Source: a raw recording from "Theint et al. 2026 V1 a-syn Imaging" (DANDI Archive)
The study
Lewy body dementias involve alpha-synuclein aggregates in cortical neurons and impaired visual perception. Thy1-jRGECO1a mice received alpha-synuclein pre-formed fibrils, which seed aggregates, or a control solution in primary visual cortex (V1), and were imaged awake through a cranial window over the following months, to ask how the pathology affects spontaneous and visually evoked activity.

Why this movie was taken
It is one of many recordings in that series, not chosen for its content. Mouse 14, awake and head-fixed, 5 months after injection; fibrils or control is not stated. Two-photon imaging of upper-layer V1. The red indicator jRGECO1a brightens when neurons and their processes fire; it does not report aggregates. Left: fluorescence. Right: same field, dF/F above each pixel's 30th percentile, black 0% to white +60%; faint flickering grain is photon noise. By protocol, gratings in one of 8 directions were shown to the opposite eye for 1 s, with 3 s of gray between; onsets and directions are not in the file. 150 frames cover 0 to 59.6 s, 0.4 s apart, each averaging four 10 Hz frames, so fast events are blurred. Rigidly aligned and smoothed; depth motion and bleaching uncorrected. Pixels 1.1 µm; orientation may be rotated or mirrored.

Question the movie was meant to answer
Which places in this field change in brightness during grating viewing, when, and how much, if at all?

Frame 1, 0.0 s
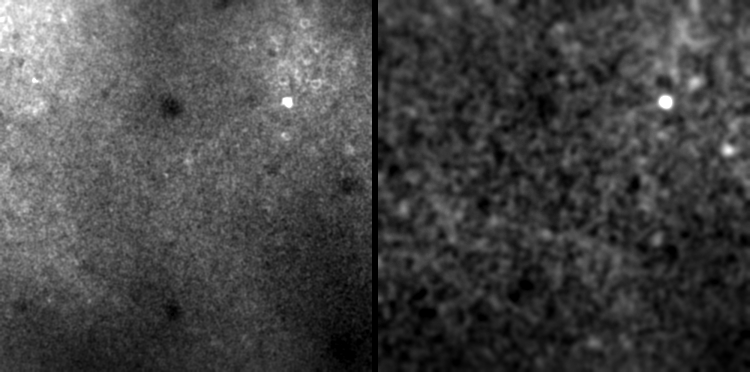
The tissue is upper-layer visual cortex of an awake mouse, where jRGECO1a, expressed mostly in excitatory pyramidal neurons under Thy1, reports calcium entering as cells spike. A mesh of dendrites and axons gives the diffuse glow. A few somata near the top, toward one side, appear as small rings, as expected when the indicator fills cytoplasm but is kept out of the nucleus. The dark round gaps are probably blood vessels crossing the plane, which hold no indicator.

In mouse V1 generally, these neurons fire sparsely, each preferring certain grating directions, with neighbours often differing. The recording asks which cells respond, how strongly and how reliably, five months after fibrils or control solution; aggregates themselves are invisible here.

At this moment the network as a whole is raised: the mesh averages about 12% above its baseline, most around the ring-shaped cells (about 17%). One compact soma beside them stands far above that, at the +60% display limit, so its calcium is probably high, from a burst already under way. A second spot near the field's edge almost reaches the limit and a fainter one lies close to the bright soma. Without stimulus times, this could be spontaneous or evoked firing, and bleaching could inflate early values; whether the soma and mesh fall and rise again will help decide.

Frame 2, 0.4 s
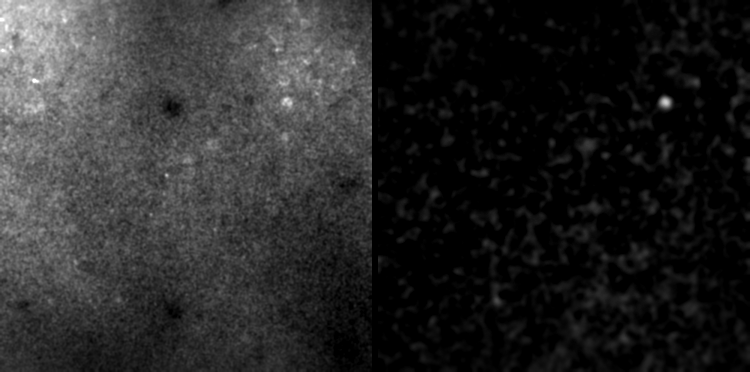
The bright soma is probably clearing calcium after its burst: its signal has dropped from the +60% display limit to somewhat below it, while remaining the strongest in the field. Once spiking slows, pumps and exchangers remove calcium. In V1 of anaesthetized Thy1-jRGECO1a mice the signal halves in only about 0.11 to 0.18 s [PMC6181368], so a partial fall within 0.4 s suggests that the cell fired into this interval. The spot near the field's edge has vanished into the background, and the soma's fainter neighbour has nearly done so.

The surrounding neuropil also fell almost everywhere, from about 12% above baseline to near 1%. Shared synaptic and axonal activity ending could empty it this fast, but so broad a drop could also include early bleaching or a depth shift. Several ring-shaped somata look less distinct and different small spots stand out, which favours some depth movement. It could therefore account for part of the soma's fall too, and nothing yet ties this decline to a grating.

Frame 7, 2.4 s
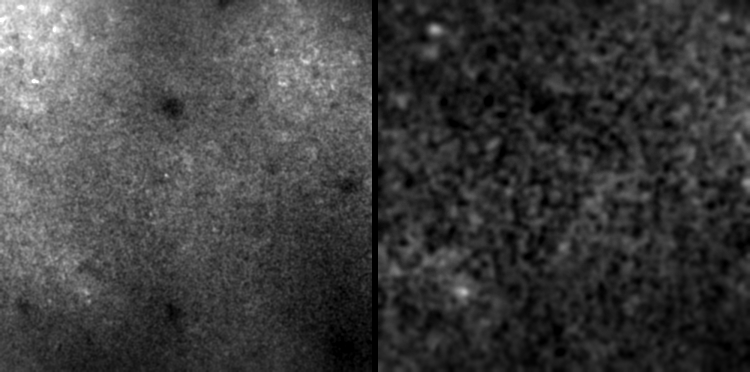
The local network moves from a quiet spell into a shared rise in activity, probably as many axons and dendrites take up calcium together. The first bright soma finished clearing by 0.8 s and has not fired visibly since, so its burst was brief. The neuropil stayed low until 1.6 s, then rose modestly across nearly the whole field by 2.0 s and remains raised. That recovery weakens my earlier bleaching explanation, since bleaching does not reverse.

Different cells now stand out, as expected from sparse firing. Two compact spots, probably somata on the side away from the first cell, stay raised at 2.0 and 2.4 s, and the lower one is strengthening. Other spots, including a close pair, faded within 0.4 s.

A grating could recruit the field this way, but so could arousal, spontaneous synchrony or a depth shift. Gratings start every 4 s, so a similar rise near 6 s would favour visual drive.

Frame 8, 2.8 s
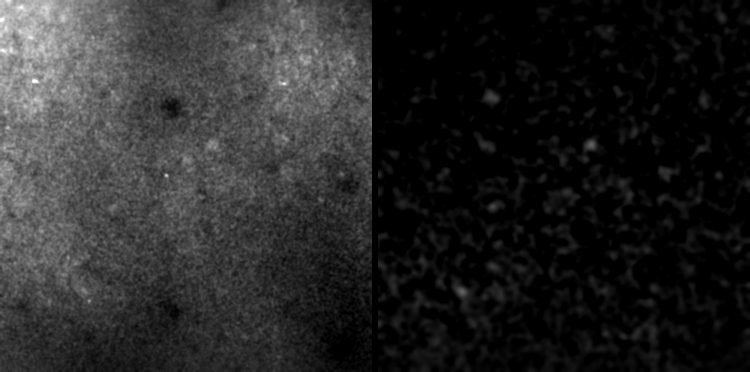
The shared rise in the neuropil has ended, or the plane has moved off it: within 0.4 s nearly the whole mesh drops from about 10% above baseline to near 1%, most completely in the upper half. Axons and dendrites falling quiet together could produce most of this, because the indicator halves within about 0.11 to 0.18 s in anaesthetized mice carrying the same transgene [PMC6181368]. Movement in depth probably contributes too: two round bodies, probably somata, become distinct near the centre as other fine structures change. The rise at 2.0 to 2.4 s could therefore be network activity, movement or both.

Of the two raised spots, the upper one is gone and the lower one has faded but still stands above its surroundings, so it is the better candidate for a cell clearing calcium after firing. One of the central bodies and a few other spots are now modestly raised against the drop. They may be newly firing cells or somata brought into focus; persistence at the same places would favour firing.

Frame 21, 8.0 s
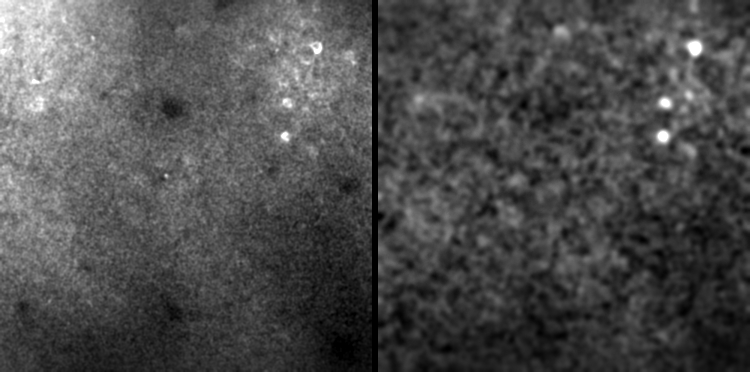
A few neurons in the ring-shaped cluster fire in turn, probably in bursts, and the wider mesh rises and falls around them. One soma reached the +60% limit at 3.6 s and was back near its surroundings by 4.4 s, when its neighbour, the soma that was bright at 0.0 s, rose moderately. At 4.8 s a patch of spots on the side away from the cluster was raised instead, up to about 45%. Two cells beside the cluster began to rise at 7.6 s, and at 8.0 s three cluster somata are at or near the limit together: the 0.0 s soma again, one just deeper, and the uppermost, which has a dark nucleus. The mesh averages about 15% above baseline, least in the lower half. Rings sharpen at the same time, so movement in depth may contribute, but such large rises in a few somata favour firing.

Near 6.4 s, where I predicted a rise, the mesh reached about 8%, much as at 2.0 s, but without strongly active somata. Somatic activity near 0, 4 and 8 s fits the grating interval better. The 0.0 s soma takes part each time, weakly at 4.4 s, so it may respond to several directions, while the others appear more selective. Three occurrences could be chance; activity near 12 s would strengthen the link.

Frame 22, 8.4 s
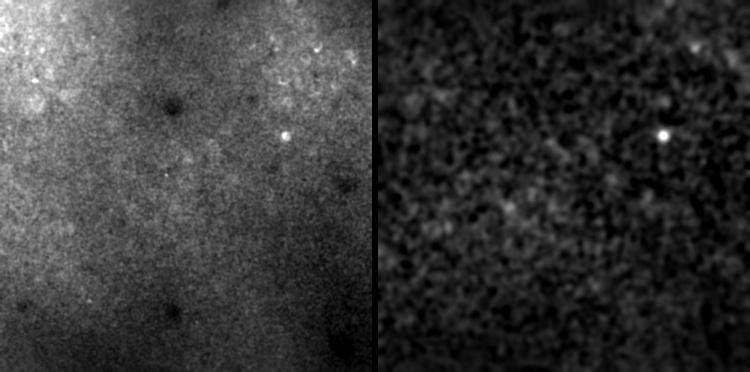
One soma still has high calcium while the rest of the cluster quietens. The cell lying deepest into the field stays at the +60% limit, so it is probably still firing or has only begun to clear a large load; the limit hides any partial fall. Its outline changes from notched to a filled disc, as if cut through a slightly different level, yet it stays bright, which makes it the strongest case here for sustained spiking.

The other two somata lose most of their signal within 0.4 s, the uppermost leaving a moderate rise and the middle one only a faint trace. With a half-decay of about 0.11 to 0.18 s, as measured in anaesthetized mice of this kind [PMC6181368], calcium clearance after shorter bursts is enough to explain this. The uppermost ring shrinks to a speck as the mesh falls across the field, so the plane may also have shifted a little in depth. The 8.0 s reading of three cells firing together stands, with bursts of different lengths.

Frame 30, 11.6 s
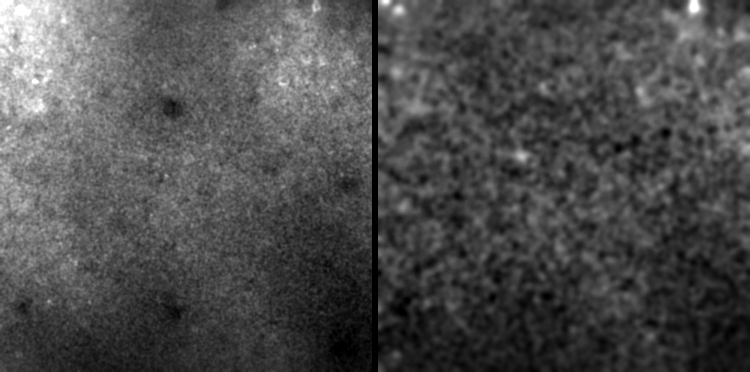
The cluster's deepest soma finishes its burst, and the network passes from a quiet spell into two shared rises close together. That soma falls from the display limit to a faint trace by 8.8 s and is gone by 9.6 s, as calcium clearance allows, although the whole field dips with it and a depth shift may exaggerate the fall. It does not return as the mesh recovers, consistent with it having stopped firing.

The first rise, at 10.8 s, lifts the mesh to about 11%, mainly in the upper half, and brings up two compact somata on the side opposite the cluster and another beside it, to about 40 to 50%. The mesh halves by 11.2 s and then jumps to about 15% at 11.6 s, again most in the upper half, while spots at the upper edge, one near the cluster, reach or approach the limit. The deepest soma stays silent, as selective cells could.

The stronger rise fits the activity I predicted near 12 s and strengthens the grating link. Small rings sharpen and the central speck dims, so depth movement again contributes, and movement or arousal could recur at the same interval.

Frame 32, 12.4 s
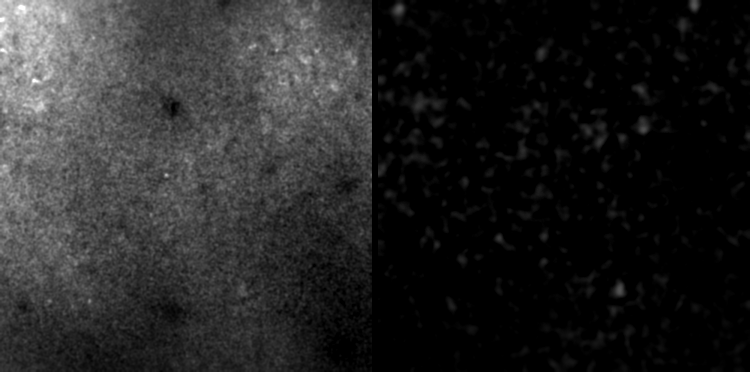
The shared rise lasts through 12.0 s, dimming slightly, and then nearly the whole mesh falls silent at 12.4 s. Calcium clearance could empty axons and dendrites this fast if firing stopped together, since the indicator halves within about 0.11 to 0.18 s in anaesthetized Thy1-jRGECO1a mice [PMC6181368]. The tissue probably also moves relative to the focal plane: a vessel's edge becomes distorted and a soma-like body appears in the lower field with a modest rise, which may simply have come into focus.

The upper-edge ring near the cluster, probably a soma, is the best firing candidate: it stays at the display limit at 11.6 and 12.0 s while the mesh dims, and keeps a faint signal at 12.4 s. A soma-sized spot near the opposite edge, only modestly raised at 11.6 s, reaches about 50% at 12.0 s and is gone by 12.4 s, as a short burst could give.

The abrupt end leaves the cause of the mesh jump open, but somata rising near 12 s continue the spacing from 0, 4 and 8 s.

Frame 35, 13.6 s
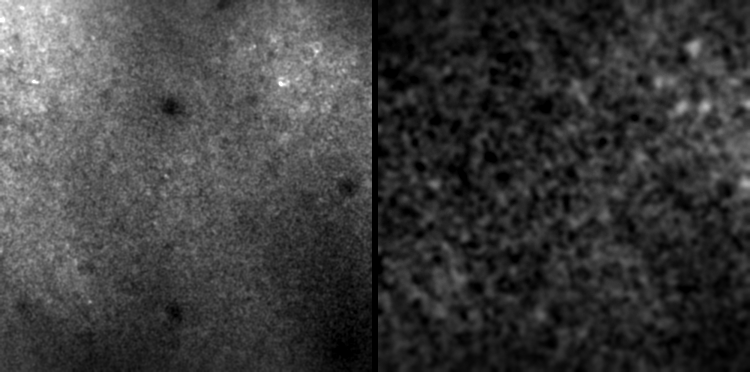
The network rises together again at 13.6 s after about a second of apparent silence, probably through a mixture of renewed calcium entry and a return of the focal plane. The mesh sinks further at 12.8 s, recovers faintly at 13.2 s, mainly on the ring-cluster side, then jumps to about 9% across nearly the whole field, most strongly beside that cluster. Calcium entry can lift jRGECO1a this quickly, but cluster rings sharpen and a bright fleck appears among them, so movement probably contributes.

A ring-shaped soma, the uppermost of the three bright at 8.0 s, and several spots in the cluster rise moderately, below the display limit. They are candidates for firing only if they persist.

The upper-edge soma is gone by 12.8 s and does not return. The lower body also vanishes by then, as a brief passage through focus would produce.

This rise comes only 2 s after the one at 11.6 s, so it does not fit one rise per 4 s grating cycle. The mesh evidently rises for reasons besides gratings, and somata are the better guide to visual drive.

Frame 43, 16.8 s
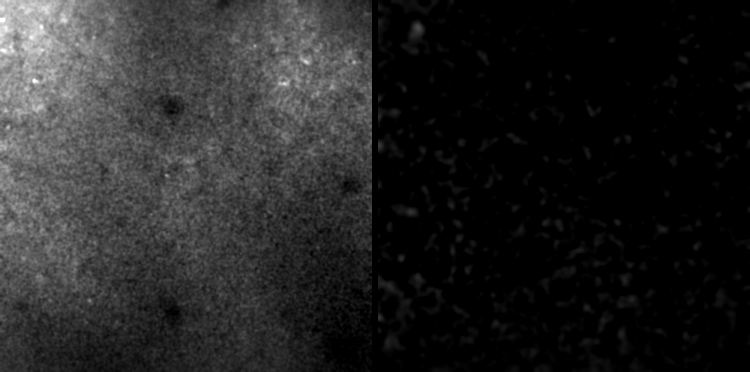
The network's shared signal stays moderately raised for about 2 s after 13.6 s, then sinks almost everywhere to or near baseline. The mesh eases from about 9% to 5 to 7% and holds there, lifts slightly to about 7% at 16.0 s, falls to 2% at 16.4 s, first in the upper half, and is almost empty at 16.8 s. Calcium clearance can account for this, but rings in the cluster change and faint bodies appear around the central speck, so a depth shift probably adds to it.

Most cluster spots from 13.6 s are gone by 14.0 s, failing the persistence test for firing. A compact body near the centre brightens only at 14.8 s, also in raw fluorescence; brief firing or passage through focus could both explain it. A soma-sized spot near the corner opposite the cluster is weakly raised at 16.4 and 16.8 s against the falling mesh.

At 16.0 s several cluster spots rise together, the brightest to about 40 to 45%, while the mesh is highest on their side. None reaches the limit, so a fourth repeat of the 4 s spacing is present but weak.

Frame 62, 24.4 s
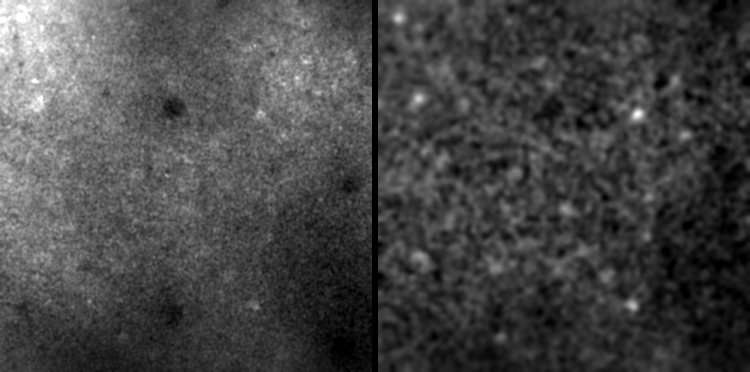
Single neurons respond against a mostly quiet network, which then rises almost everywhere at 24.4 s. The clearest is a soma between the central speck and the nearer edge: it begins to rise at 20.8 s, reaches about 50% at 21.2 s while the mesh is only about 5% up, and is nearly gone by 22.0 s. So local a rise and fall fits a short burst followed by calcium clearance. A soma at the edge opposite the cluster, already seen at 10.8 s, brightens at 22.0 s and is gone by 23.2 s.

The mesh lifts briefly at 18.8 s and again from 20.4 s, is raised mainly away from the ring cluster at 22.0 s and mainly on the cluster side at 23.2 s, and jumps to about 12% at 24.4 s. Shared calcium entry probably contributes, as may depth movement, since the lower vessel gap blurs. A spot just deeper than the cluster nears the limit at 24.4 s and another in the lower field stands out, also in raw fluorescence; they are firing candidates if they persist.

The 16.8 s corner spot is gone by 18.0 s. Somatic activity near 21 and 24.4 s continues the 4 s spacing loosely.

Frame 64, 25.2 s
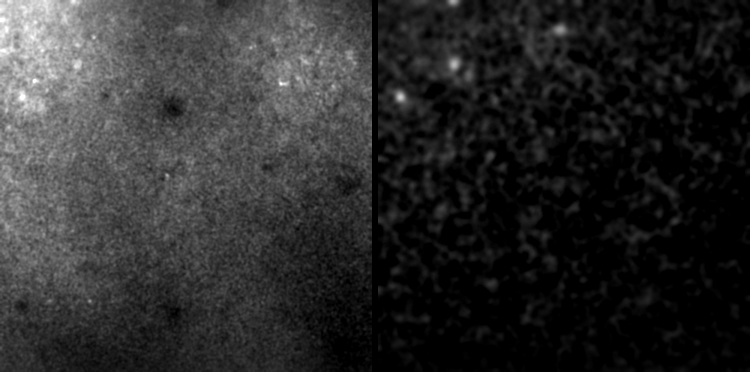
The shared signal collapses within 0.8 s: axons and dendrites lose over half their rise by 24.8 s and are near or below baseline in most of the field by 25.2 s, most completely in the lower half. Calcium clearance can explain so stepwise a fall, though the central speck and the cluster's bright fleck sharpen as the mesh empties, so a return of the focal plane probably adds to it.

The two firing candidates from 24.4 s leave only faint traces at 24.8 s and are gone by 25.2 s, which fits clearance after brief firing. The soma between the central speck and the nearer edge, which fired at 21.2 s, rises again to about 30% at 24.8 s, roughly 4 s later, so it may respond to two successive gratings.

Against the fall, two compact somata on the side opposite the ring cluster brighten, weakly at 24.8 s and to nearly 40% at 25.2 s, also in raw fluorescence. They are not the cells of 24.4 s, but the same pair that rose together at 10.8 s, and the edge one also rose at 22.0 s. Returning at fixed places favours firing, perhaps driven by shared input, over a chance passage through focus.

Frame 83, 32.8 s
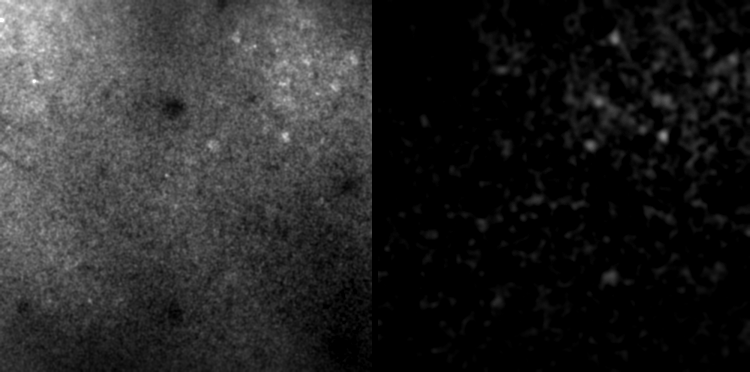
The neuron that was bright at 0.0 s fires strongly again: its soma rises to about 40% at 31.6 s, reaches the +60% limit at 32.0 s while the mesh is falling, and clears to a trace by 32.8 s. The return comes 32 s after its first burst, exactly eight 4 s grating cycles. If the eight directions are shown in a fixed order, the same one would be back, so this is the first good sign of a direction-locked response. A soma just deeper, one of those active at 8.0 s, is modestly raised at 31.6 and 32.8 s.

Earlier, a corner soma opposite the cluster stays near or at the limit from 27.2 to 28.0 s, favouring firing; it was also raised at 11.6 and 12.0 s. At 27.6 s two spots deeper than the cluster reach about 45%, and at 28.4 to 28.8 s a ring-shaped soma at the cluster's outer edge stays raised against a falling mesh.

Axons and dendrites rise together at 27.6 s (about 10%), 30.8 s (10%) and 31.6 s (8%), and sit at or below baseline from 28.8 to 30.4 s, when some rings sharpen. Shared calcium entry and depth movement probably both contribute, so the somata remain the better guide.

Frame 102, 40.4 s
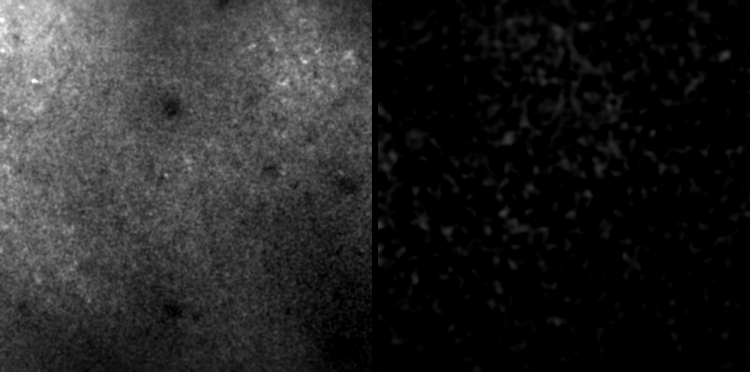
Neurons of the ring cluster repeat earlier responses. The soma that was at the limit at 3.6 s returns to it at 35.6 and 36.0 s, while the mesh is only about 6% up, and clears by 36.8 s. At 39.6 to 40.0 s five somata in and beside the cluster rise together to about 45% or more, some near the limit, including the uppermost soma of 8.0 s. Both return 32 s after their first bursts, as the 0.0 s soma did, in the order expected if eight directions are repeated. The deepest 8.0 s soma does not clearly return, and most of the others at 40.0 s were not prominent at 8.0 s, so responses vary between trials. All are nearly gone by 40.4 s.

Other cells fire outside that pattern. A soma at the upper edge reaches the limit at 37.6 s, and one at the edge opposite the cluster stays near 40% from 36.4 to 38.0 s, also in raw fluorescence. A soma in the lower field brightens at 38.8 s.

Axons and dendrites are nearly silent at 35.2 s, rise to about 8% at 37.6 s and 7% at 40.0 s, and are almost quiet at 40.4 s. A dark gap deeper than the cluster clears then, suggesting some depth movement.

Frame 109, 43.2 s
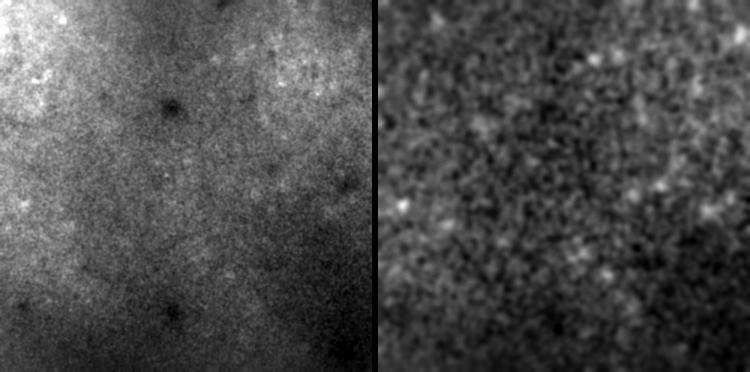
A few neurons become active before the surrounding network rises together. After axons and dendrites stay near baseline through 41.2 s, calcium creeps up by 41.6 s, mainly on the cluster side. By 42.4 s compact somata stand out against a still modest mesh. One in the cluster's outer part fades by 42.8 s while its close neighbour, also active at 39.6 s, strengthens to about 50%, so these cells do not simply follow a common signal. A soma at the cluster's inner margin and one in the lower field stay raised from about 42 to 43.2 s, which favours firing in both.

At 43.2 s the mesh jumps to about 15% almost everywhere, least in the lower corner on the cluster side. An edge soma opposite the cluster brightens to about 55%, also in raw fluorescence; it last rose to a similar level at 12.0 s. The upper-edge soma of 11.6 to 12.0 s also begins to rise. These returns about 32 s later, together with the field-wide rise that accompanied them then, fit a repeated grating direction.

Depth movement probably contributes: cluster rings sharpen as the central speck fades at 42.8 s, then blur as it returns.

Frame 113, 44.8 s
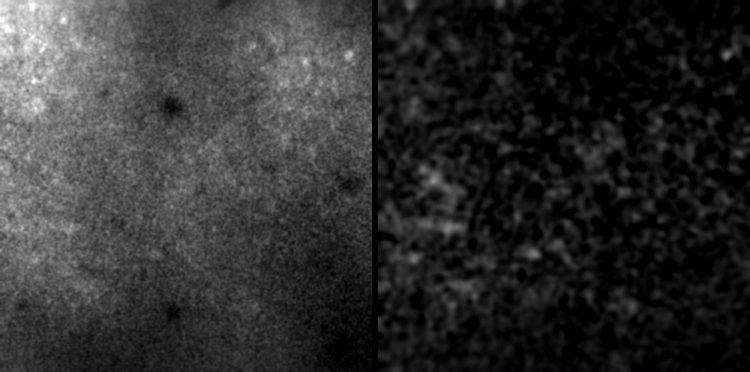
The network's shared rise peaks at about 19% at 43.6 s, the largest of the movie so far and strongest in the upper half, and then ends. Axons and dendrites dim gradually through 44.4 s, as falling activity could produce. By 44.8 s the mesh has dropped to about 4%, least of all left around the ring cluster. Calcium clearance can be this quick, but the lower vessel gap, blurred during the rise, sharpens and the central speck is faint, so depth movement probably contributes.

Two somata pass the persistence test. The edge soma opposite the cluster stays at the display limit at 43.6 and 44.0 s, also in raw fluorescence, while the mesh dims; it falls to about 35% at 44.4 s and is gone by 44.8 s, the stepwise decline expected after a burst. The upper-edge soma near the cluster is at the limit at the same two times. Both were bright together at 12.0 s, so they repeat as a pair after 32 s, a strong sign that they respond to the same grating direction.

The inner-margin soma sinks into the strong mesh by 43.6 s. A cluster-side soma, also active at 40.0 s, is bright at 44.4 s and keeps only a faint rise at 44.8 s.

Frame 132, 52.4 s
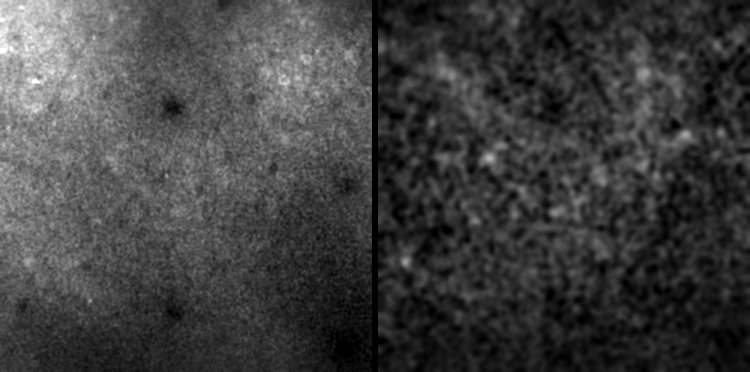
A neuron opposite the ring cluster, near the field's edge, gives the clearest single-cell response of this interval. Its soma begins to rise at 48.4 s, nearly reaches the display limit at 48.8 s and is still about 40% up at 49.2 s, also in raw fluorescence, while almost all axons and dendrites around it sit near baseline. So local and persistent a rise is probably a burst of spikes. It is gone by 50.0 s, as calcium clearance allows. A weaker rise returns there at 51.2 s, and a faint one was already present at 44.8 s. The nearby spot at 52.4 s lies about one soma-width away, so it is probably a neighbour.

The wider network is nearly silent at 46.0 s, rises together at 47.2 s (about 9%), quiets by 48.8 s, lifts at 50.8 s (6%), is nearly silent again at 51.6 s and rises to about 10% at 52.4 s. Shared calcium entry may contribute, but at 52.4 s thin dark lines, perhaps capillaries, appear and the central speck fades, so depth movement probably does too.

This soma was not prominent 32 s earlier, so unlike several cluster cells it gives no repeat, and its firing could be spontaneous.

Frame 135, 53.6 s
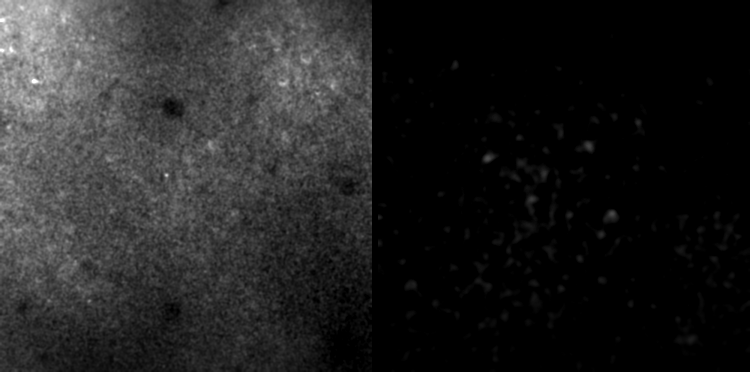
A neuron between the central speck and the nearer edge gives one of the most convincing calcium transients so far. Its soma is moderately raised at 52.4 s, reaches the +60% limit at 52.8 s, dims at 53.2 s and leaves a trace at 53.6 s. A fast rise and stepwise fall in one place, also visible in raw fluorescence at 52.8 s, fit a short burst followed by calcium clearance. It is the soma that peaked at 21.2 s, and its response returns about 32 s later, adding to the cells that repeat after eight grating cycles. A second soma toward the nearby upper corner follows a similar course, emerging from a diffuse patch; it also rose at 10.8 and 25.2 s, so it shows no such repeat.

Axons and dendrites stay active through 52.8 s, fade by 53.2 s, and are almost all at or below baseline by 53.6 s. As the central speck and vessel gap sharpen, depth movement probably exaggerates this collapse and the somata's last dimming. Faint new bodies could simply be entering focus.

The edge spot from 52.4 s is gone by 52.8 s, so its firing is unproven.

